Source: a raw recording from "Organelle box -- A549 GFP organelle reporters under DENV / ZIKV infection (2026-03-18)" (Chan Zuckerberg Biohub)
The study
Live human A549 lung adenocarcinoma cells, each well carrying one GFP organelle marker, were imaged by spinning-disk confocal with Dengue virus, Zika virus or no infection (two control wells).

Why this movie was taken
It is one of nine RAB11A fields from the Zika well, D6, in a collection for comparing organelles across conditions; it was not chosen for what it shows, and may be uneventful. Left: GFP-RAB11A, a recycling endosome marker, as the archive's maximum projection, which may not span the cells' full depth. Right: one plane of label-free phase, reconstructed from brightfield. Scale 0.353 µm per pixel. There are only four frames, at 0, 6, 12 and 18 h after the first; filming began a few hours after virus was added, exact delay and dose not given. No channel reports which cells are infected. Contrast is fixed, with gamma 0.7; the brightest parts can saturate. There is no correction for bleaching, drift or focus. Cells may move, divide or detach unseen between frames. Fields of one well may overlap and are not independent replicates.

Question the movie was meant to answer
Do the distribution and brightness of RAB11A, and the shape and number of the cells, change over 18 h in the Zika well, and how does this compare with uninfected wells?

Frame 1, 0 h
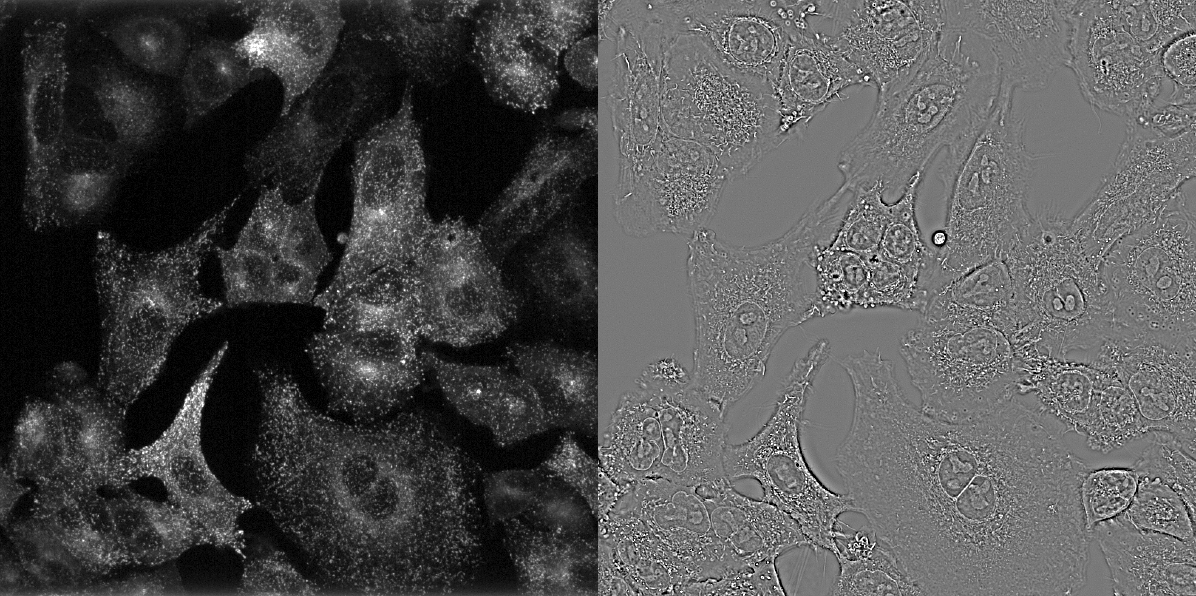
These A549 cells use RAB11A, a small GTPase, to return internalised receptors and membrane to the cell surface. In its active, GTP-bound state RAB11A sits on recycling endosomes and recruits effectors that link them to motors and tethers. Vesicles typically pass through a hub near the centrosome, then travel outward along microtubules and actin. Zika virus enters by endocytosis, replicates on remodelled ER and leaves through the secretory route, so infection could disturb this traffic directly or through stress and loss of cell shape. The experiment asks whether it does.

At this first time point recycling looks ordinarily organised. Many cells hold a bright juxtanuclear RAB11A cluster, probably the pericentrosomal hub, with puncta dispersed to their edges and nuclei largely excluded. The very large, flat cell has two abutting nuclei encircled by RAB11A, and its puncta are spread thinly over a wide area; a narrow, tapering neighbour is packed with them to its tip. Brightness differs greatly between cells, probably reflecting expression and thickness as much as endosome abundance.

Most cells are spread and attached, with clear nuclei and nucleoli, in a layer with open gaps. I see no widespread rounding, but infection cannot be assigned to any cell, and filming began after virus addition, so this is not a pre-infection baseline.

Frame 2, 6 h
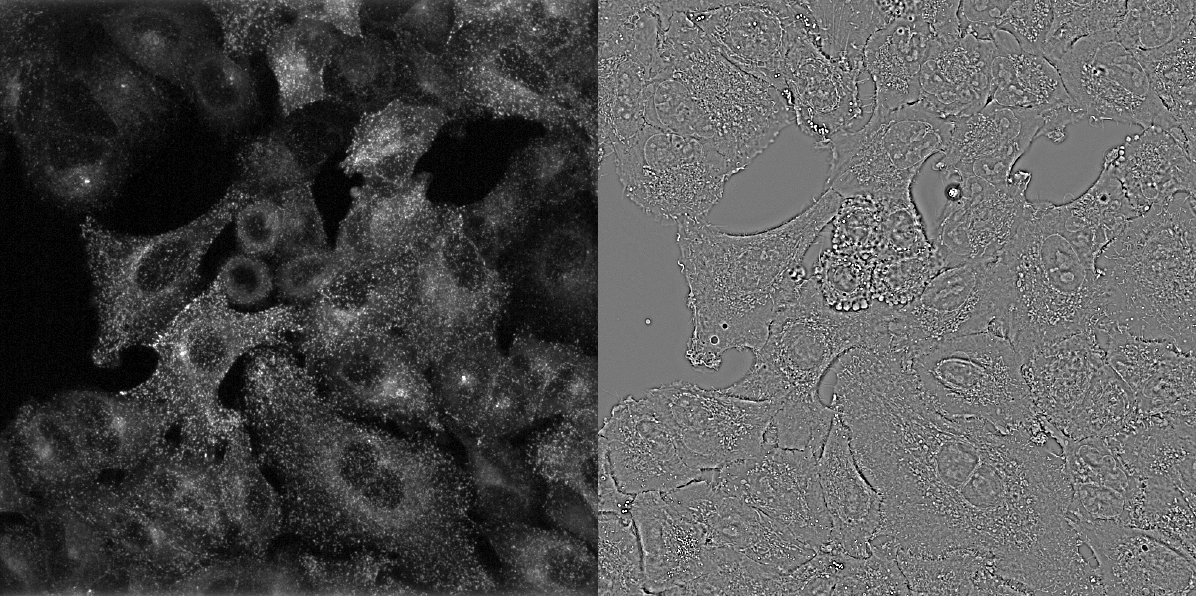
Most cells kept recycling organised while they migrated and spread, so cell-free area fell from about 12% to 6% of the field. The tapering, RAB11A-packed cell changed most: its nucleus moved about 45 µm into the gap, and the cell became broad and multi-armed. Its puncta now sit farther apart, with a bright juxtanuclear focus and others lining its margins. Its footprint grew from roughly 1,000 to 1,500 µm² while its mean signal fell only slightly, so the same endosomes are spread through a wider cell without loss of RAB11A. Recycling endosomes are known to return integrins to moving edges, and a RAB11-family effector supports A549 motility (PMC5739595). The binucleate cell keeps its paired nuclei and dispersed puncta. A cell at the top edge did the opposite of clustering: its hub, the largest bright one in the field at 0 h, has dispersed to about half its peak brightness.

The compact, granular group of four, already beaded along one side at 0 h, rounded further. Beads now line its whole margin, and RAB11A became a dim, blurred ring around the nucleus in two or three of its cells, with few resolved puncta. The taller cells may carry endosomes out of the imaged depth, so the blur does not prove that recycling endosomes dispersed. Infection is not needed to explain this: a pair of cells in an uninfected well shows the same beaded rounding and dim, diffuse RAB11A at its 6 h frame.

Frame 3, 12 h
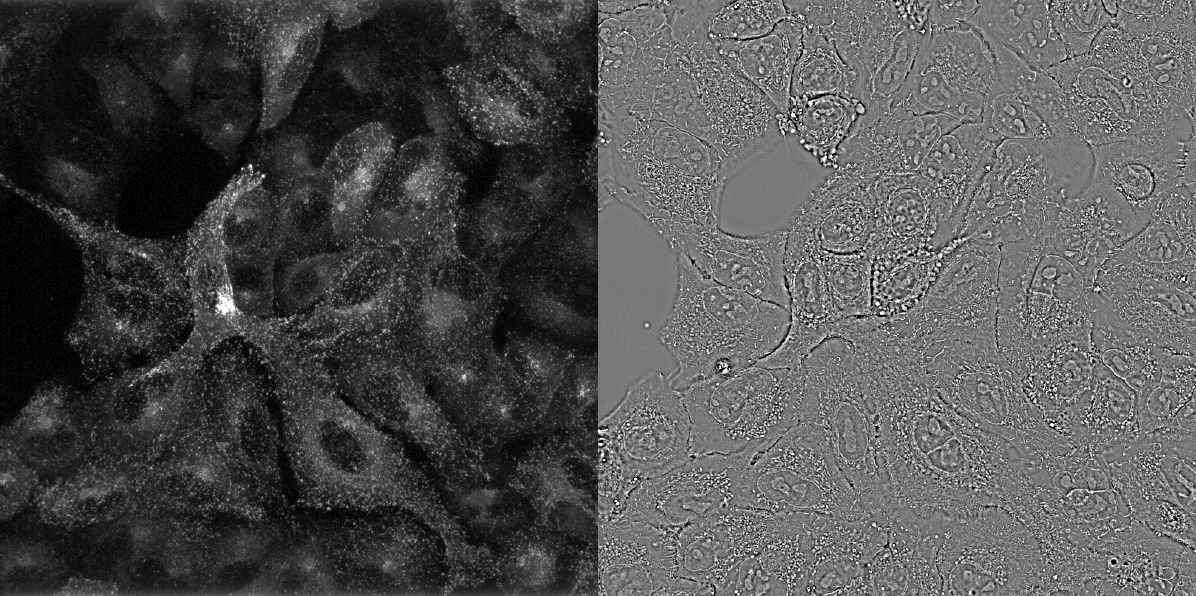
The compact, granular group flattened again. Most of its cells lie against one another with clear nuclei and smoother borders, and dim RAB11A foci beside some nuclei replace the blurred rings; one member is still beaded. So the rounding was reversible, and temporary height that carried endosomes out of the imaged depth explains the rings. The beaded uninfected pair also flattened by this time.

Proliferation is now adding to migration. The spread cell beside the left-hand gap, which had one nucleus at 0 and 6 h, has been replaced by two cells. They share a straight border, have similar nuclei and RAB11A brightness, and carry their RAB11A hubs on opposite outer sides. It probably divided in this interval, though the division fell between frames.

What is probably the multi-armed cell bends around the compact group, with RAB11A gathered at the tip of one arm. The bright area of its juxtanuclear cluster is about three times larger than at 6 h. Recycling endosomes have probably gathered at its pericentrosomal hub, through more inward transport or slower exit, though a thicker cell body would also brighten it. Since the top-edge cell's hub faded earlier, hubs vary both ways between cells, which is no evidence of a Zika effect.

The binucleate cell kept dispersed puncta around its paired nuclei but halved its footprint, from roughly 3,900 to 1,900 µm², narrowing to a spindle as neighbours filled in around it. Its mean RAB11A rose, as expected when endosomes are packed into less area.

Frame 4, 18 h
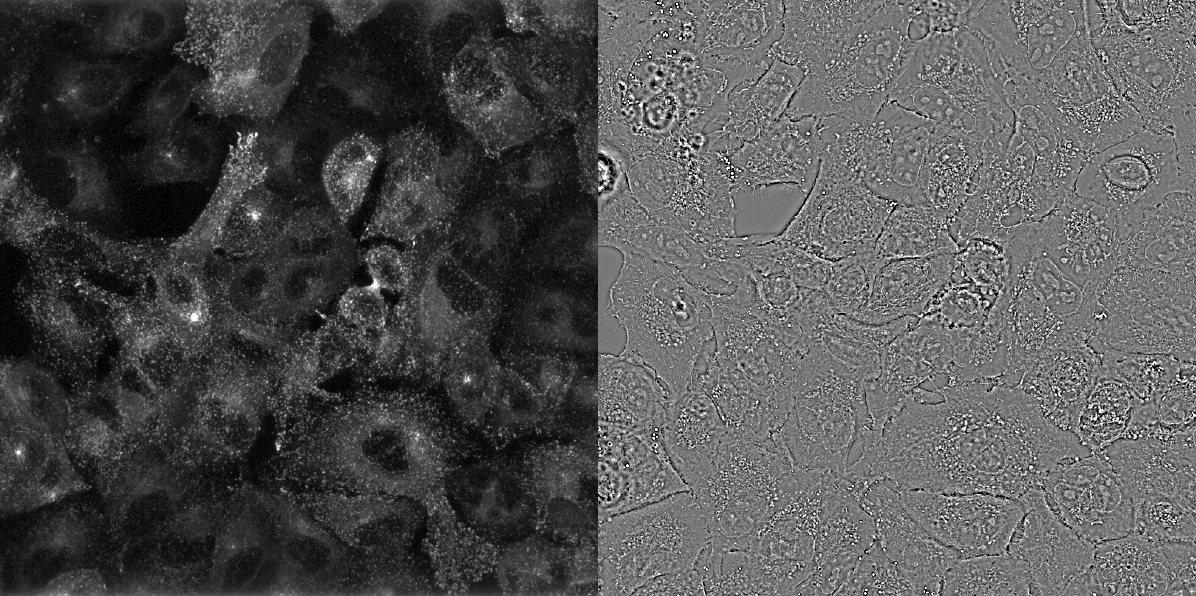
Most cells still recycle from a juxtanuclear hub with dispersed puncta, and the layer is almost closed, with only small gaps left. In what appears to be the multi-armed cell, the swollen cluster is now one compact spot beside a RAB11A-ringed nucleus, its bright area reduced to about a third. Its endosomes have probably condensed around the centrosome, while its arm along the gap keeps RAB11A in a frayed tip. The compact group is now fully flat, its last beaded member included, and one of its cells has gained a bright, tight hub where only a dim focus lay at 12 h. Hubs therefore remodel in individual cells, but compact foci are no more numerous across the field than at earlier times.

Next to that group, two small rounded cells share a bright RAB11A focus at their junction. They occupy about the place of a flat, puncta-rich cell seen at 12 h, so they may be its daughters finishing division; RAB11 and its effector FIP3 are known to move into the furrow and midbody (PMC3310825). Division was not seen, and two stressed neighbours could look alike.

The binucleate cell has broadened again around its nuclei, with dispersed puncta. At the upper left, coarse refractile bodies have appeared, probably remains of a dead cell settled on the layer: the cell beneath still has a RAB11A-outlined nucleus and an organised hub, and similar refractile clumps occur in an uninfected well. A large coarse cell at the left edge also keeps its hubs. None of this can be attributed to Zika.

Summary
RAB11A recycling endosomes collect receptors and membrane near the centrosome and return them to the surface, so their layout follows cell shape and the cytoskeleton. At 0 h most A549 cells combined a juxtanuclear hub with dispersed puncta, in a layer with open gaps. By 6 h cells had spread into the gaps, and a tapering cell packed with RAB11A became broad and multi-armed. A compact, already beaded group rounded further, with RAB11A blurred into rings in some of its cells; most had flattened by 12 h and all by 18 h. One cell beside the left-hand gap probably divided between 6 and 12 h. At 12 h what appears to be the multi-armed cell held an enlarged juxtanuclear cluster and a RAB11A-rich arm tip; by 18 h the cluster was a compact spot. The large binucleate cell halved its area between 6 and 12 h, probably squeezed by neighbours, and kept dispersed puncta. At 18 h refractile bodies lay over cells at the upper left, while the layer stayed attached and its RAB11A organised.

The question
In this field, yes for shape and number, little for RAB11A. Cell-free area fell from about 12% to 6%, 4% and under 1%, and nuclei countable by eye rose from about 40 to more than 50 by 12 h, through migration and division. RAB11A was redistributed in single cells, in both directions, without a field-wide shift: its mean over cell-covered area stayed within about 10%, compact foci did not multiply, and the brightest 1% dimmed by about 16%, which flattening or bleaching could cause.

Uninfected fields behave alike. In three of them gaps closed from about 8–23% to under 1%, and the brightest 1% dimmed by 8–25%; two other Zika fields also closed, dimming by about 20%. Uninfected cells also showed reversible beaded rounding with dim RAB11A, as well as overlying refractile clumps. So I find no Zika effect on RAB11A or cell loss here. A subtle one remains possible: infected cells are unmarked, there is one Zika well, and there is no pre-infection frame. In A549 cells infected at an MOI of 0.1 or 1, layer impedance had fallen to baseline by 76 h (PMC9431523), so 18 h of filming may simply be too early.

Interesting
1. A juxtanuclear focus in a cell at the right stays within about 2 µm from 6 to 18 h, after a shift of about 7 µm, while a hub at the top edge dispersed and the multi-armed cell's enlarged and condensed. Hubs may be steady in settled cells and remodel in migrating ones. Moderately sure of the persistence, less of the cause. Test: frequent three-dimensional imaging with centrosome and microtubule markers.

2. Two rounded cells at 18 h share a RAB11A focus. It could be a cytokinetic bridge, where RAB11 and FIP3 are known to go (PMC3310825), or a membrane-delivery site at a new contact. Low confidence. Test: image every few minutes with tubulin and midbody markers.

3. Beaded rounding with dim RAB11A was reversed within about 12 h here and in an uninfected well. It may be a temporary loss of spreading that carries endosomes out of the imaged depth. Fairly sure that it is reversible and needs no virus. Test: full-depth stacks with an adhesion marker.

4. The refractile bodies at 18 h could be read as ER-derived vacuoles, which Zika drives in other cells (PMC6971992), but an organised cell lies beneath them, so settled remains of a dead cell are likelier. Test: stain for Zika envelope or NS3 and ER.

